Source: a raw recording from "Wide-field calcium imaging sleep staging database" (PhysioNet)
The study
A collection of GCaMP recordings of 12 mice, taken at 16.81 Hz and scored by the authors in 10 s epochs as wake, NREM, REM or artefact, so that calcium images are paired with sleep stages.

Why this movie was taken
It is one recording of many, from mouse Ms10. This minute was picked to include a change of state if there was one, not for what it shows, and may be uneventful. Scores for successive 10 s epochs: awake, awake, awake, NREM, NREM, awake. No stimulus is mentioned; the exact GCaMP line is not stated. One grey-scale panel shows the whole dorsal cortex from above, with the front apparently up. Grey reports GCaMP signal change: mid-grey is baseline, white +2.7%, black -2.7%; outside the brain is also black. Contrast is fixed throughout. 504 frames cover 0 to 60 s (about 0.12 s each), each the mean of 2. Enlarged 4-fold; scale not recorded. Single cells are not resolved. The whole-brain mean appears to have been removed, so brain-wide changes are hidden and regions can look opposed.

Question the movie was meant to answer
How is calcium signal distributed across the dorsal cortex over time, and does its pattern differ between scored states?

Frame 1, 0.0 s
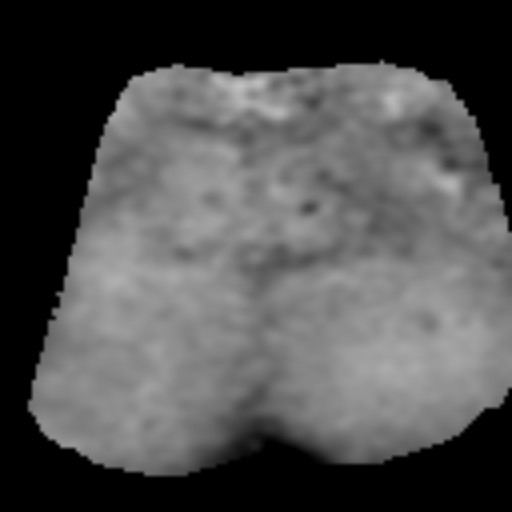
The mouse's dorsal cortex lies in view from above, with frontal and motor areas toward the front, somatosensory cortex lateral to them, retrosplenial cortex along the posterior midline and visual cortex behind. When its neurons fire, calcium enters and GCaMP brightens, so each pixel pools the somata, dendrites and axons of many cells, weighted toward superficial layers. In other work, the thalamus, callosal fibres and neuromodulators such as noradrenaline and acetylcholine shape this activity: wakefulness favours desynchronised patterns tied to movement and sensation, whereas NREM favours slow alternation between firing and silence, spreading over wide territories. The recording asks whether regional patterns shift as this mouse goes from wake to NREM and back.

In this epoch, scored awake, the cortex has no strong regional event. Parietal, visual and lateral somatosensory cortex of both hemispheres sits slightly above baseline, by roughly 0.2 to 0.5%. Medial sensorimotor cortex is just as high in one hemisphere but near baseline in the other, whose frontal cortex is slightly low. With the global mean removed, this shows relative balance, not total activity. The small paired bright and dark spots in frontal cortex, sharpest at the anterolateral edge of one hemisphere, are probably vessels displaced by slight brain movement or blood absorption rather than local firing. The dark posterior midline notch probably reflects venous sinus or the window's edge. One frame cannot reveal rhythm or confirm the state.

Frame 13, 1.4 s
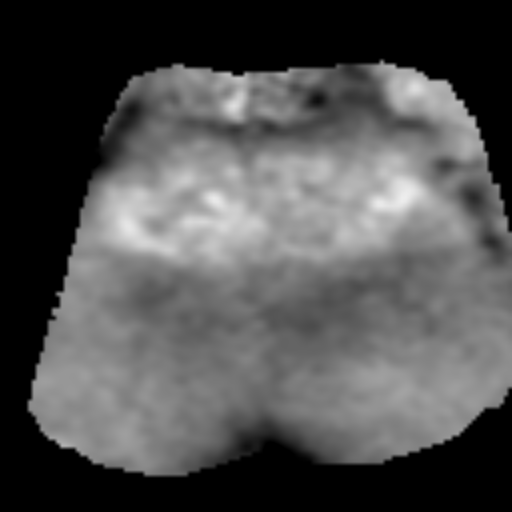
Sensorimotor cortex has become active relative to the rest of the dorsal cortex, probably because the awake mouse is starting to move. A weak rise appears near the midline of one hemisphere by about 0.5 s and strengthens over the next half second. Between 1.2 and 1.4 s, activity recruits a bilateral band with strong lateral foci, probably spanning motor and limb somatosensory cortex. Callosal coupling, shared thalamic drive, motor commands and sensory feedback could all contribute to this rapid pairing.

Medial parietal and anterior retrosplenial cortex, just behind the band, falls below baseline while visual cortex changes less. Mean removal can create an apparent opposition, but subtracting one value everywhere would not carve out this local trough, so these areas differ in activity. The dark patches that sharpen along both anterolateral margins fit brain or vessel displacement, consistent with movement, although displacement could also distort the signal nearby. No behaviour is recorded here to confirm it.

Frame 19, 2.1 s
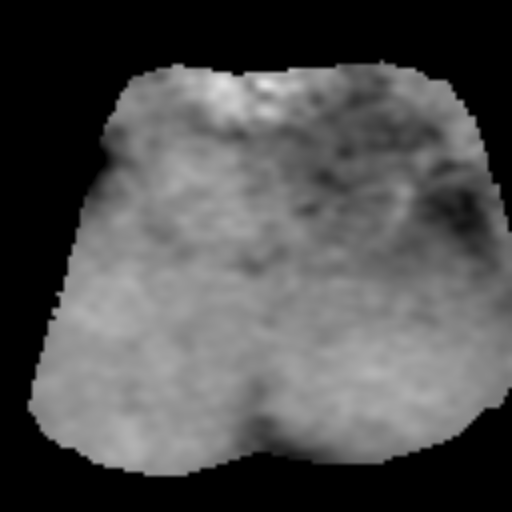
The sensorimotor burst ends here. Its band holds until about 1.7 s, weakens abruptly by 1.8 s and then fades over the next few tenths of a second. Neurons have probably stopped firing together, and the slower tail would reflect calcium clearance and its release from GCaMP. The medial parietal trough fills in over the same period, so the contrast between the regions really collapses, although mean removal hides which side changed more.

The hemispheres no longer match. One returns close to baseline, while the other's frontal and motor cortex falls below it, leaving a thin active arc along its lateral sensorimotor edge. That arc may mark limb or face somatosensory cortex still receiving feedback. The undershoot could be local inhibition, but its dark specks and the deepening lateral patch also fit blood absorption or vessel displacement. Frontal midline signal rises but flickers, so it is weak evidence of firing. A single brief burst fits waking, not a sleep rhythm.

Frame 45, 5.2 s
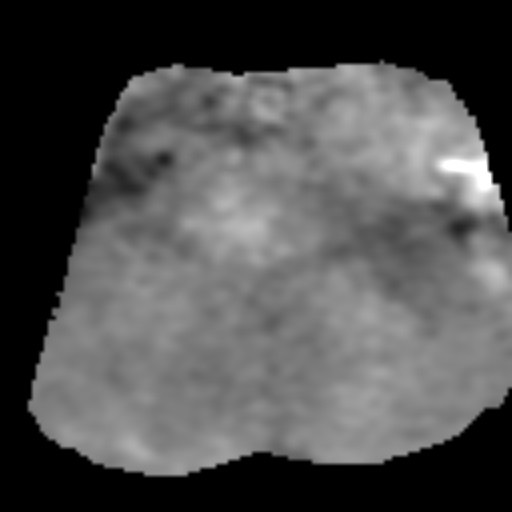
Sensorimotor cortex passes through a recovery phase, then a smaller focus becomes active. The one-sided undershoot deepens to about 2.6 s, covers most of that hemisphere's frontal and somatosensory cortex, and largely lifts by 4.2 s. Its peak about a second after the burst, with dark specks, would suit vessels dilating and blood absorbing GCaMP light, but the burst was bilateral, so local suppression remains possible. Parietal and visual cortex of both hemispheres sits relatively high at 2.6 s and fades as the undershoot lifts, so mean removal probably contributes to this opposition.

From about 3.2 s, medial motor cortex, perhaps including hindlimb cortex, rises beside the midline, mainly in the other hemisphere. It peaks near 4.2 s and persists more diffusely, probably reflecting sustained local firing. The sharp bright streak and adjacent dark spot at one anterolateral margin keep their places but vary in strength, while the opposite margin darkens. That suggests shifted vessels or brain during movement, not cortical firing. The uneven regional pattern still fits wakefulness.

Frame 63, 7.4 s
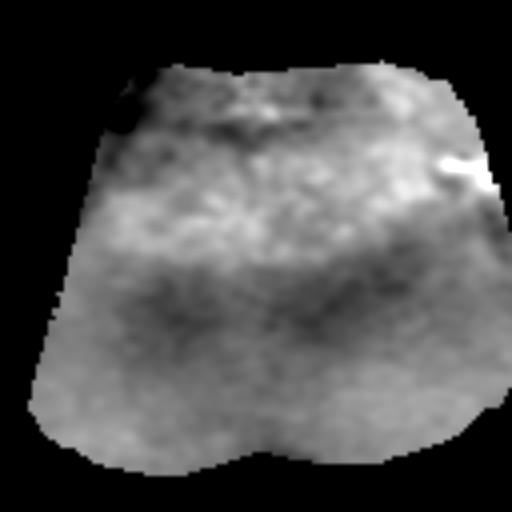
Sensorimotor cortex fires together again, repeating the 1.4 s pattern about six seconds later. Until 7.0 s, medial motor cortex keeps its modest focus while lateral somatosensory cortex of one hemisphere stays low. Within the next 0.4 s, activity fills a bilateral band, and parietal cortex just behind drops into paired troughs. This return suggests a recurring network state, probably another movement, with motor commands and limb feedback recruiting both hemispheres through callosal and thalamic paths. The troughs may reflect inhibition or reduced drive, exaggerated by mean removal.

By 6.3 s, before the burst, a dark branching line crosses frontal cortex with a stem along the midline. Its shape fits a large vein and sagittal sinus, seen through displacement or a change in blood volume; the blackening anterolateral margin likewise suggests movement or blood rather than silenced neurons. Two bursts this far apart do not make a slow-wave rhythm, so wakefulness still fits.

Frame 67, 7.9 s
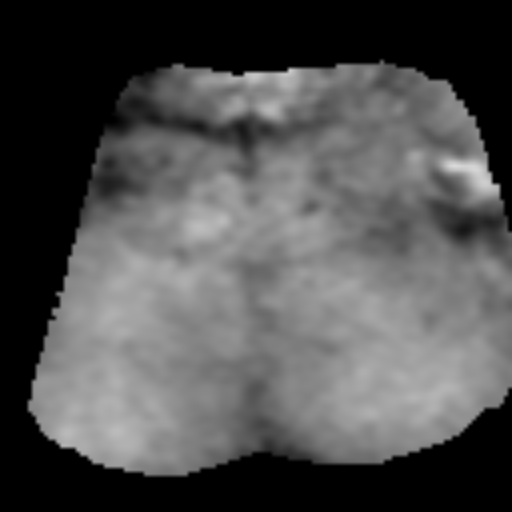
The second sensorimotor burst ends here: motor and somatosensory neurons have probably stopped firing together, leaving GCaMP to dim as calcium is cleared. The bilateral band fades steadily from 7.5 s and is nearly gone by 7.9 s, without the sharp step at 1.8 s. The parietal troughs fill over the same half second, so the two regions again lose their contrast together, as if both belong to one brief network event.

One small focus outlasts the band beside the midline in one hemisphere, perhaps medial motor or hindlimb cortex that is still firing. In the other hemisphere, lateral sensorimotor cortex slips slightly below baseline, while parietal and visual cortex rise modestly on both sides. That posterior rise may be partly mean removal rather than new firing.

The frontal vein and midline sinus stand out more darkly, and the dark patch beside the bright anterolateral streak deepens, suggesting continuing displacement or blood-volume change. Recovery this brief still fits wakefulness.

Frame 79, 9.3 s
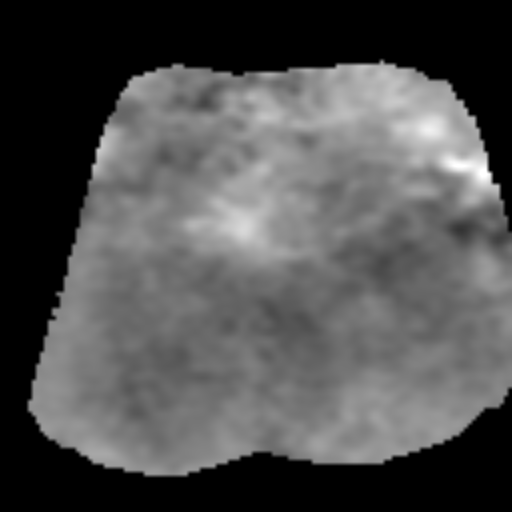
Sensorimotor cortex repeats the sequence that followed the first burst: an undershoot, then renewed activity beside the midline. Motor and somatosensory cortex sinks lowest around 8.1 to 8.3 s, this time in both hemispheres, though deeper in one (about -0.6 against -0.3%), with dark specks that fade by 8.8 s. This timing, under a second after the burst, could suit dilating vessels absorbing GCaMP light or reduced firing.

Parietal cortex meanwhile swings from paired troughs to highs near +0.8%, and visual cortex is almost as high, so nearly the whole posterior cortex except the midline rises together. Mean removal could produce much of this broad rise as sensorimotor cortex falls, although neurons rebounding from inhibition could add to it.

From 8.8 s, medial motor or hindlimb cortex brightens into a compact focus, strongest by 9.1 to 9.3 s and mostly in the hemisphere with the weaker undershoot. Its neurons probably resume firing, perhaps for posture or movement, while parietal and much of visual cortex falls slightly below baseline. The low patch in the other hemisphere now lies further back in lateral somatosensory cortex. The growing anterolateral bright spot adjoins the vessel artefact, so it is weak evidence of firing.

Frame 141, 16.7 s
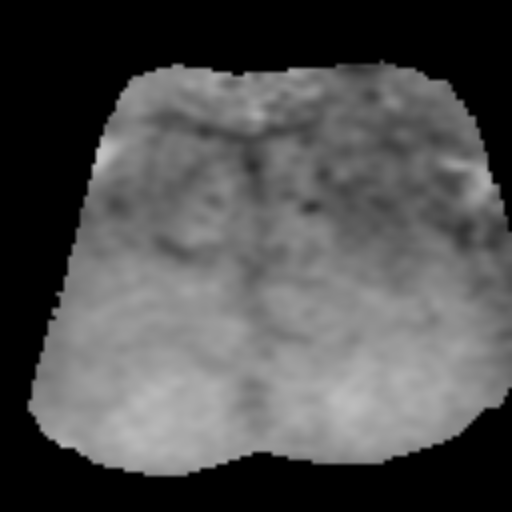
Sensorimotor cortex fires in a third strong bilateral burst at about 16.1 s, and within half a second the pattern reverses. Before it, parietal troughs and sensorimotor activity recur more weakly: parietal cortex is low at 9.8 s, recovers by 10.5 s as frontal and motor cortex of one hemisphere dips, and falls again at 11.5 and 13.0 s behind a modest bilateral band, with weak contrast by 14.0 s. From about 15 s the trough deepens again and frontal and motor cortex rise above it. At 16.1 s lateral sensorimotor cortex reaches about 1.3% on both sides while parietal cortex falls to about -1.3%. The cortical margins shift abruptly in the same frames, so the mouse probably moved, with motor commands and feedback driving the burst.

The burst collapses by 16.5 s, and by 16.7 s motor and somatosensory cortex sits below baseline, more so in one hemisphere, while parietal and visual cortex are high on both sides. This is the same sequence as after the 1.4 and 7.4 s bursts. Sensorimotor neurons have probably stopped firing together, and mean removal probably inflates the posterior rise. Vessels dilating after activity could absorb GCaMP light, and the dark frontal vein, midline sinus and vessel-like spots would fit; but this laboratory has elsewhere divided haemoglobin absorption out of its GCaMP signals (PMC5648115), so displacement or a true fall in firing remains as likely. The epoch is still scored awake.

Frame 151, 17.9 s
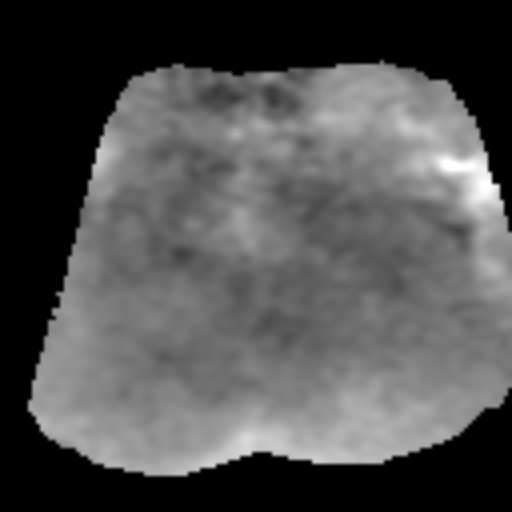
The posterior-dominant pattern peaks and breaks up as activity moves back toward the midline motor region. Parietal and visual cortex strengthen to 16.9 to 17.1 s, with a sharp border against low sensorimotor cortex, then fade from 17.3 s; by 17.9 s medial parietal and retrosplenial cortex lies below baseline. Neurons there have probably reduced their firing, though mean removal may deepen the fall.

Meanwhile medial motor or hindlimb cortex rises on both sides of the midline, peaks near 17.7 s and is already weakening, as in the focus that followed earlier undershoots. Lateral sensorimotor cortex does not join it, so this is not another full burst.

The frontal vein flips from dark to bright by 17.5 s while the frontal pole in front darkens and the posterior midline edge brightens. This favours brain displacement over the vessel dilation I stressed at 16.7 s. The anterolateral frontal brightening in one hemisphere, growing around the vessel streak, is therefore ambiguous. Movement in an awake mouse would explain much of this.

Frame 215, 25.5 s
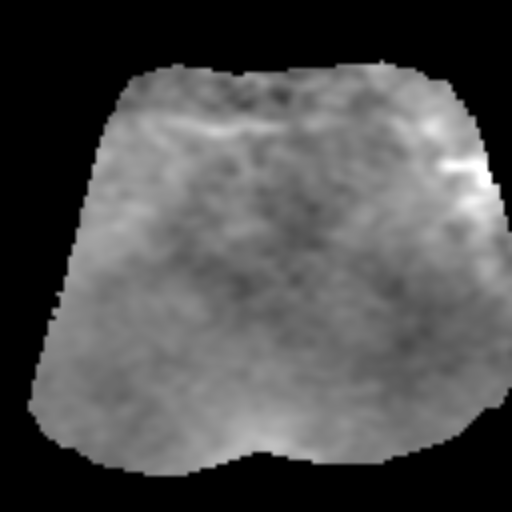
Sensorimotor cortex becomes co-active with paired parietal troughs in two main episodes, with a near-flat pause between. In the first, parietal cortex is already at about -1.1% by 18.7 s and stays low while a focus beside the midline persists. The motor band then strengthens late, peaking at 20.9 s at about 1.0% in one hemisphere and 0.7% in the other, as parietal cortex is recovering. Both anterolateral margins darken abruptly in that frame, suggesting a movement. Regional contrast is nearly gone by 21.7 s.

In the second episode the parietal troughs are deepest at 23.1 s, ease at 23.9 s, drop again at 24.2 s as lateral sensorimotor cortex rises on both sides, and clear by 25.1 s. Parietal neurons on both sides are probably inhibited or losing drive while sensorimotor neurons fire, but the late band at 20.9 s shows that the two do not always peak together. Retrosplenial cortex between the troughs stays nearer baseline at 23.1 s, then its anterior part joins them by 24.2 s. Repeated movement or fluctuating arousal could drive this.

Sharp streaks beside the midline return in the same places, so vessels may shape what I had called purely medial motor foci. The anterolateral vessel signal flips dark then bright, and the frontal vein ends bright, suggesting displacement or blood-volume change. The irregular repeats do not establish a slow-wave rhythm, and this epoch is still scored awake.

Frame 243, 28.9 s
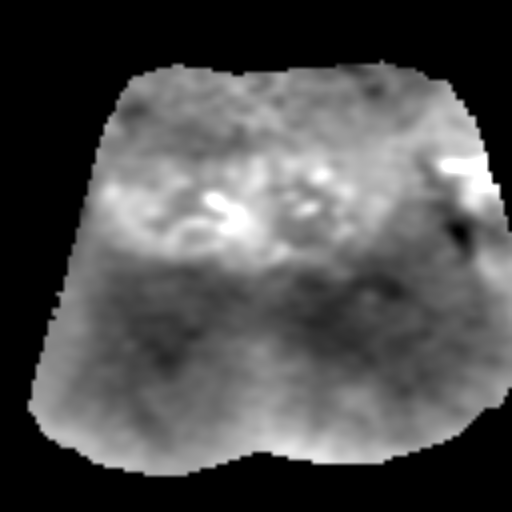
Sensorimotor cortex builds into the strongest co-active band so far, but this time slowly and after parietal cortex has already dropped. Paired parietal troughs appear by 26.1 s and deepen to 27.8 s, while motor cortex shows only a weak focus near the midline. The band then spreads through motor and limb somatosensory cortex and intensifies by 28.9 s, reaching further laterally in one hemisphere as the troughs extend toward visual cortex. Because the troughs lead, inhibition triggered by the full burst cannot explain their start; falling thalamic or neuromodulatory drive to parietal neurons is possible, though mean removal probably deepens them later.

The brightest spots within the band are sharp and recur in place, so displaced or less blood-filled vessels probably add to broader neuronal calcium. A dark patch appears beside the anterolateral streak by 28.3 s, again suggesting movement. The slow build could also reflect changing arousal, but this epoch is scored awake, and one ramp does not show NREM.

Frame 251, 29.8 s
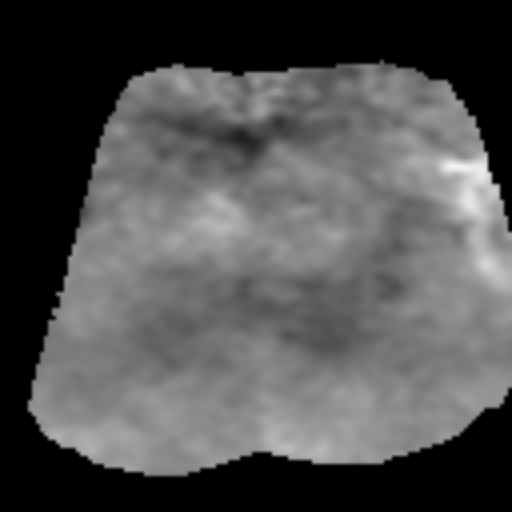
Sensorimotor cortex now ends its slow build: motor and limb somatosensory neurons have probably stopped firing together, and GCaMP dims as calcium is cleared. The band holds until 29.0 s, then fades smoothly over about 0.7 s, leaving a weak focus beside the midline in one hemisphere. This decline is much faster than the build-up, and no sensorimotor undershoot has followed yet.

Parietal cortex recovers unevenly. Its trough deepens slightly in one hemisphere until about 29.2 s and is still faintly present at 29.8 s, while the other side nearly fills. Parietal neurons there probably regain their drive later, so the trough is not simply a mirror of the band.

The sharp spots fade in place with the band, which weakens my displacement reading: they may be local activity, or its glow between vessels. The frontal vein darkens separately from 29.2 s, fitting blood-volume change or slight movement. Contrast is low just before the first NREM-scored epoch, but this cannot show sleep onset.

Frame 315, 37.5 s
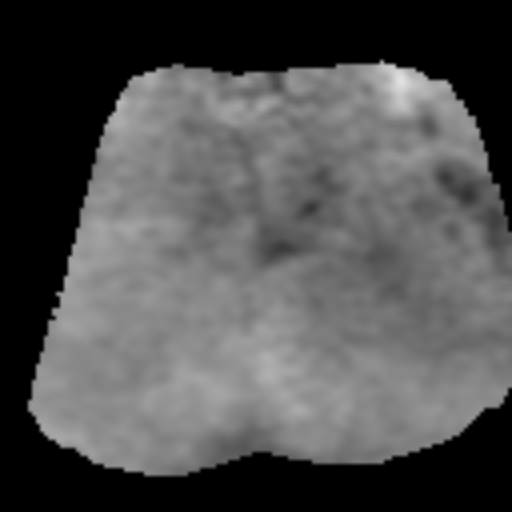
Parietal cortex drops repeatedly in the first epoch scored NREM, and then sensorimotor cortex dims briefly on both sides without any burst before it. Paired parietal troughs appear at 30.8 s, ease, deepen to about -1.2% at 32.0 to 32.2 s, half recover by 33.2 s and return at 33.6 to 34.2 s with a modest motor and limb somatosensory band. Both weaken by 35.0 s. The same pattern in sleep-scored cortex weakens my movement explanation; drowsiness or shared thalamic and neuromodulatory drive may produce it too.

Motor cortex also dips as the troughs lift, at 32.6 and 35.1 s. The clearest dip comes at 36.9 to 37.1 s, when sensorimotor cortex falls to about -0.7 to -1.2% on both sides for a few tenths of a second. In the following frames the anterolateral vessel streak turns from bright to dark and the bright posterior midline edge fades, which suggests a small jolt of the brain. A brief movement or arousal within this sleep-scored epoch is therefore possible. A low without a preceding burst also shows that such dips need not be the aftermath of local firing.

By 37.5 s, medial motor cortex is still somewhat low and posterior cortex nearly even. This need not mean quiet cortex: widespread, synchronous NREM slow waves would be largely removed with the mean.

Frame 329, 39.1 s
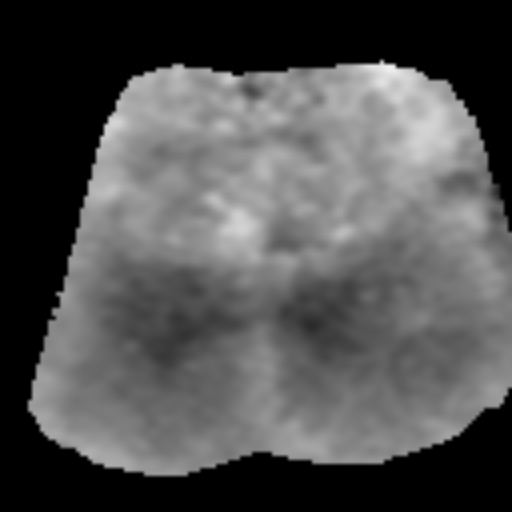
Sensorimotor cortex recovers first, and parietal cortex on both sides then drops out of activity, late in the first NREM-scored epoch. Between 37.5 and 38.2 s medial motor cortex climbs back from its low and forms a weak focus beside the midline in one hemisphere, while parietal cortex slips from near baseline to about -0.4%. Both then change little until 38.5 s. Parietal cortex steps down to -0.8% by 38.7 s with no further motor rise, and at 39.1 s it falls again to -1.1% just as the motor or hindlimb focus brightens sharply. The low reaches weakly into visual cortex while midline retrosplenial cortex stays nearer baseline.

The order is therefore mixed: early motor recovery and parietal decline overlap, one parietal step comes alone, and the last step is shared. Parietal neurons may lose thalamic or neuromodulatory drive, or enter a regional silent phase of a slow wave, and mean removal could tie the two territories together. Its presence in both scored states means this pattern alone does not mark sleep.

Anterolateral frontal cortex of one hemisphere brightens from 38.7 s, possibly from firing, but beside the shifting vessel signal.

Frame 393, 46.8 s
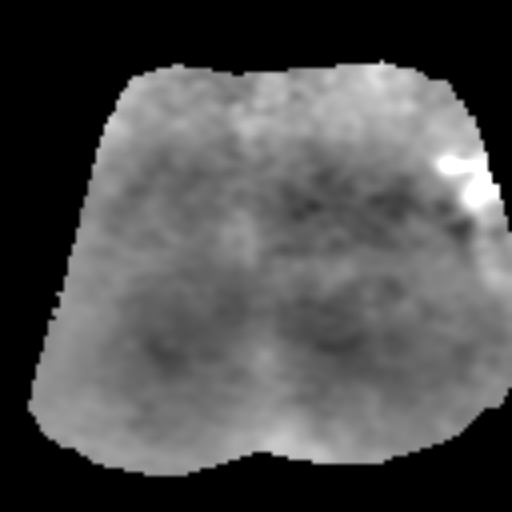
Parietal cortex falls into two deep lows in the NREM-scored period, the deepest so far, each joined by a broad rise in front. The first low reaches about -1.8% at 39.8 s, as medial and lateral sensorimotor cortex brighten on both sides, and eases to -0.6% by 40.8 s without clearing. The second reaches about -1.7% at 43.2 to 43.4 s, with lateral sensorimotor cortex above 1%, then nearly vanishes within about 0.8 s. Posterior neurons probably share reduced thalamic or neuromodulatory drive, then regain it together; a regional slow-wave phase is possible. Lows over three seconds apart are too slow to be single cycles of the usual NREM delta rhythm.

Troughs and a weak midline focus return by 44.7 s and ease at 45.6 s. By 46.8 s sensorimotor cortex falls mainly in one hemisphere while parietal cortex stays mildly low, so the two need not alternate. The dark specks resemble the waking undershoots, but no sensorimotor burst comes just before, so blood absorption following local firing is a poor explanation.

The adjacent anterolateral vessel signal turns sharply bright from about 44.7 s and gains a dark neighbour by 45.6 s, pointing to displacement. A brief movement or arousal within this NREM epoch is possible, but no behaviour confirms it.

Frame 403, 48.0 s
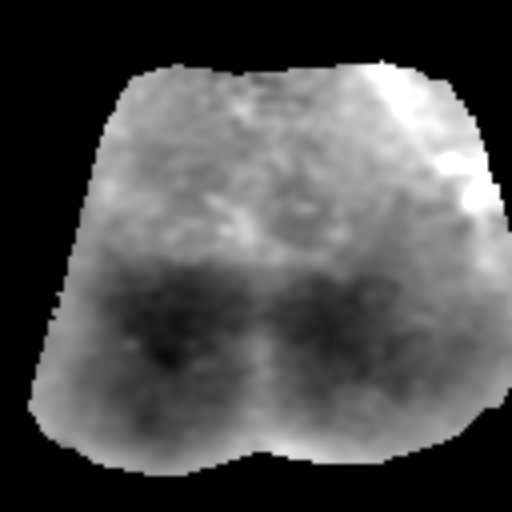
Parietal cortex on both sides drops into another deep low, still within the NREM-scored epoch and as deep as the two before it. The mild trough hardly changes until 47.2 s, is clearly darker by 47.4 s and keeps deepening to 48.0 s (about -1.7%), spreading back into visual cortex, especially in one hemisphere, while midline retrosplenial cortex stays nearer baseline. Neurons across these paired areas have probably reduced their firing together, and GCaMP dims as calcium is cleared. Shared loss of thalamic drive or a regional silent phase of a slow wave would fit, but a single fall cannot separate them.

Sensorimotor cortex rises over the same 0.8 s, by nearly 1%. Because it starts from a one-sided low, it ends only modestly above baseline, with a focus beside the midline rather than a full band. The two territories therefore still move in opposite directions here; what differs is the level from which motor cortex starts, and mean removal probably exaggerates the contrast.

Anterolateral frontal cortex of one hemisphere brightens in step with the trough, as at 39.1 s. This repeated pairing hints at real firing, though its sharp edge and nearby vessel signal keep displacement possible.

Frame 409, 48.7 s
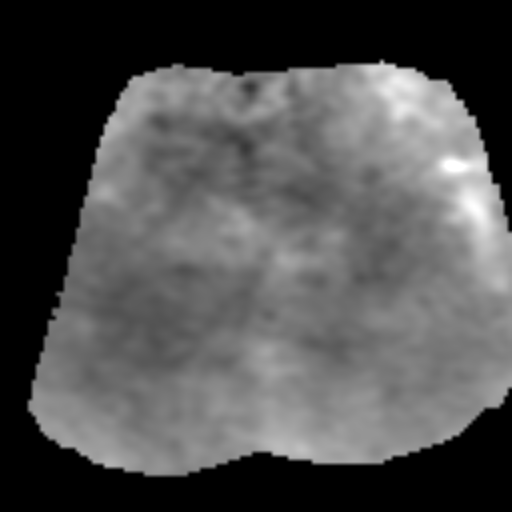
Parietal and visual cortex come out of their deep low within about 0.7 s, probably because neurons there resume firing together and calcium re-enters them. The trough stays deep until about 48.1 s. It begins to lift by 48.2 s in the hemisphere with the anterolateral brightening, then clears quickly on both sides from 48.4 s, leaving a mild low in the other hemisphere. Entry and exit each take roughly 0.7 to 0.8 s around a deep phase of about a second. A regional slow-wave silent phase ending in NREM could look like this after GCaMP slows it, but similar troughs occurred in waking.

Medial sensorimotor cortex keeps a clear focus until 48.3 s, then loses it as the trough fills, so the two still end together even though no full motor band formed. Frontal and motor cortex slips below baseline by 48.7 s as the frontal vein darkens, so mean removal and blood absorption may both contribute. The broad anterolateral signal fades in step too, strengthening the case for some real firing there, while its sharp vessel spots persist.

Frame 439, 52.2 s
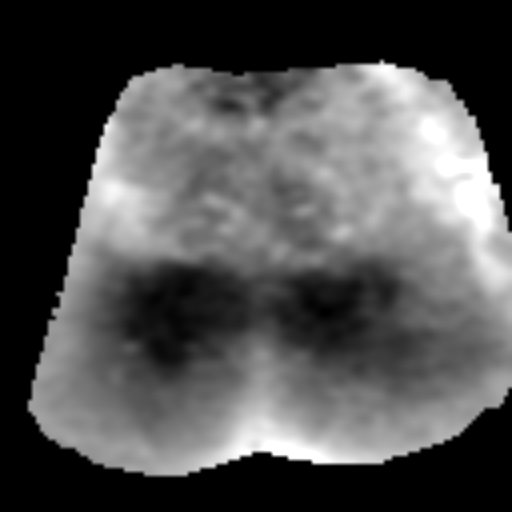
Parietal cortex falls in two stages to what looks like its deepest low so far, as the score changes from NREM to awake at 50 s. After near-even activity at 49.3 s, paired troughs return by 49.9 s in posterior parietal and visual cortex. They shift forward by 50.5 s, hold at moderate depth to 51.7 s, then plunge by 52.2 s. Parietal neurons probably lose shared drive first, then fall silent together. A surge elsewhere could deepen the final drop through mean removal, but not give it this paired shape.

With the plunge, lateral somatosensory cortex, perhaps its face region, brightens on both sides, while medial motor cortex shows only small streaks. Facial movement on arousal could explain this, though 10 s scores cannot time waking. The strongest anterolateral signal includes the vessel artefact, and the bright posterior midline edge and dark frontal pole may reflect displacement. A deeper trough in a wake-scored epoch weakens my slow-wave reading at 48.7 s.

